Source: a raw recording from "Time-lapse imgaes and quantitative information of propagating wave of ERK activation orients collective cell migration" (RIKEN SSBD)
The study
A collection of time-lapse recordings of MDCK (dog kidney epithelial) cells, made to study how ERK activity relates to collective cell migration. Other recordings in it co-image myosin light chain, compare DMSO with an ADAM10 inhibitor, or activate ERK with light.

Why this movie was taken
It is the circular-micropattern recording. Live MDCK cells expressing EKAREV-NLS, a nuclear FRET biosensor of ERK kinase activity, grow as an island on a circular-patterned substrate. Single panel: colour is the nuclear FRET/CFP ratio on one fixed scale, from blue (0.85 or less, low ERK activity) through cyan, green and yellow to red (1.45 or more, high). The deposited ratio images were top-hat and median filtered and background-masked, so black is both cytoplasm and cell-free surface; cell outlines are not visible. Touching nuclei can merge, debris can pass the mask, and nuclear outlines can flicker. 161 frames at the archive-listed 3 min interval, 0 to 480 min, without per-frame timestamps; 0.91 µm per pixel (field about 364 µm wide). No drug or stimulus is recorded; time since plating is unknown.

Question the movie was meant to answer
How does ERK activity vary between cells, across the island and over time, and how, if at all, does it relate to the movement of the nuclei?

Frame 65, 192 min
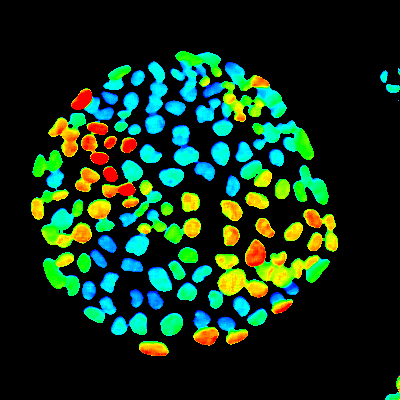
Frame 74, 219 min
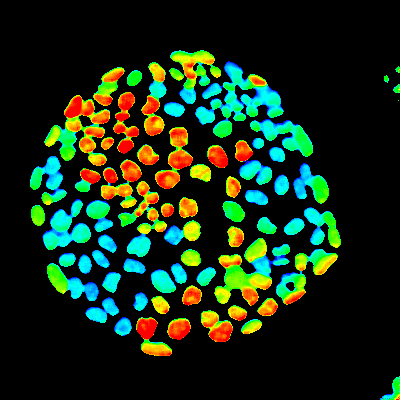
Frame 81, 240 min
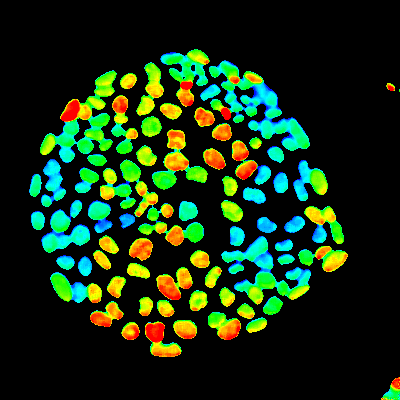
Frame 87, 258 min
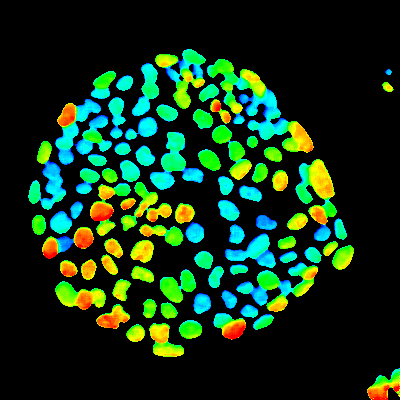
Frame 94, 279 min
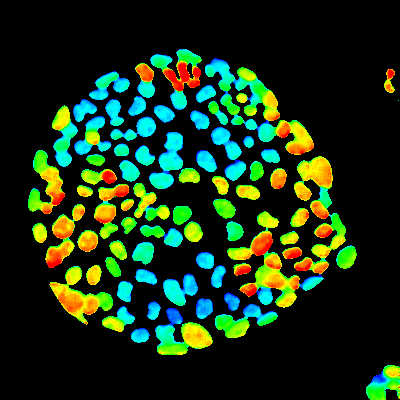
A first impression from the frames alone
Cells rotate counterclockwise while most ERK waves run clockwise. Seen: from about 180 min most interior and rim waves travel clockwise, while nuclei drift counterclockwise, first at the lower and right rim and round nearly the whole edge by 258 min. Known: in other MDCK sheets cells migrate against ERK waves. Inference: a closed disc could turn that rule into a symmetry-breaking loop, in which waves of one handedness and rotation of the other stabilise each other. Rim drift began before the broad waves, so rotation may instead have chosen the wave handedness. Some right-rim activation at 240-258 min ran with the drift.

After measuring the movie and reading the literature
Cell disc turns against its circling ERK waves
In the one round island of kidney cells filmed, a two-armed wave of ERK signalling circled clockwise for about two to three and a half hours while the cells crept counterclockwise, but the creeping had begun before the circling wave and went on at about the same speed after it faded.

Everything here rests on one disc, and nothing was perturbed, so cause is untested.

The first reader saw cells turning one way and ERK waves the other. In the interior that is real. Creeping begins at the right and lower rim (hourly rim mean 4-6 um/h) in the first three hours and then becomes general: 61 of 90 tracks are counterclockwise at 0-150 min, 102 of 104 at 180-330 min and 105 of 109 later. The total turn is only 25-37 degrees in 8 h.

ERK activity has no net handedness before 180 min. Afterwards 5 of 6 stripes at r 95-125 px and 4 of 5 at r 60-95 run clockwise, and the directional bias beats direction-symmetric surrogates. The wave has two arms: winding +2 for up to 222 min (p = 0.008), under four different filters. At the outer rim only 4 of 8 stripes are clockwise and the bias is not significant. The one-arm component ran the other way at first, and counterclockwise stripes appear near the end. So the reader's 'rim' and 'to the last frame' are too broad.

The known MDCK rule, stepping against the wave, holds inside: ERK-high cells beat ERK-low cells in 36 of 39 sector-hour blocks, and none of 19 displaced-angle nulls matched the 3.3 um/h effect. It also held before the waves had a handedness. A strip culture shows the same sign more weakly.

Several results speak against a loop in which waves and rotation hold each other up. Rim rotation came first. It did not slow as the rotor faded. ERK-low cells alone turned at about three quarters of the mean speed. The fastest, outermost cells show no against-wave step beyond null. At r 60-95 px velocity peaked about 9 min before ERK. Local wave direction did not predict tangential speed after 180 min, and early at the rim it did so with the wrong sign.

The simplest account is rim-led rotation of unknown origin plus wave-locked steps from a rotor whose handedness may have been set by the rotation, or matched it by chance (one in two). Frame-by-frame masking and filtering cannot choose a turning direction; band-pass blurs only timing; selection of a striking disc cannot be excluded.

The nearest opened paper is the cochlear study, with helical ERK waves opposed to flow. The source rule is known through a review; its text was unavailable and may already show this disc. A new case of a known kind.

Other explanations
1) Mutually stabilising symmetry-breaking loop (the first reader's), ~15%. For: rotation about doubled as handed waves appeared; the cell-level rule holds in the interior. Against: order of onset, persistence as the rotor faded, no rim coupling. Persistence could be memory longer than the ~1 h left in the film.
2) Rotation chose the wave handedness (pulling, or front-rear polarity). For: order of onset; at r 60-95 px velocity leads ERK by ~9 min. Could be the upstream step of the best explanation; not separable from it here.
3) Coincidence of two handednesses: agreement with the rule has probability 1/2 with one rotation and one rotor, ~20%. Does not explain the phase-locked steps.
4) Common cause: ERK-high cells are simply faster along their own polarity. Does not predict the inward steps of ERK-high cells where waves ran outward and outward steps where they ran inward, but may apply at the rim.
5) Artefact, <3%. Drift: stable edges. Colour clipping: 1.3% of pixels. Filtering: the depositors' top-hat, median and masking act frame by frame and have no preferred turning direction; spatial averaging and band-pass blur timing and could make spurious winding, but direction-symmetric surrogates rarely did and unfiltered thresholded stripes agree. Excerpting: nothing is known before or after the 8 h; choice of this disc by the authors could favour a striking case.
6) Intrinsic MDCK chirality: untestable with n = 1.

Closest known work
Nearest paper opened: PMC7935486 (passages). In the cochlear duct, helical ERK waves run opposite to coherent cell flow, with a mechanochemical-feedback model. Same: ERK wave and cell flow opposed on a curved path. Differs: mouse organ with a base-apex axis, not an isotropic disc. It quotes 2.5 um/min for MDCK waves; here ~1.8-3.8.
PMC9573968 (review, opened at passages): reports Aoki et al 2017, cells move opposite to ERK waves and scanned light waves drive migration. Same rule; no disc in the passages read. Aoki et al itself was not available.
PMC12395394 (passages): model of stretch-excitable tissue with self-sustained spirals; no cell rotation in the passages read.
PMC9943890 (passages): T84 colonies rotate CW or CCW equally; cites synchronised MDCK rotation only in 100-200 um discs. No ERK match.
PMC8548211 and PMC12377714, passages: leader-to-follower ERK waves in released sheets. PMC7892579: find words gave no match.
Left as possibly new: a two-armed ERK rotor in a closed disc that is itself turning the other way, in one island; not checked against the source text.

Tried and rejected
Stage drift as cause: early upward translation of 4.8 um/h exists, but the sector average stays CCW and edges are stable. Rotation fully independent of ERK: rejected in the interior, not at the outer rim. Wave direction alone setting motion: tangential velocity did not reverse where waves ran CCW; the regression was null after 180 min and opposite in sign at the early rim. Handed waves before 180 min: none. No radial response beyond null except weakly before 180 min. Strip as rotation control: no closed circuit, mean drifts <1 um/h. Ten open-access searches found no report of a counter-rotating ERK rotor and MDCK disc; that limits the search, it does not prove absence.

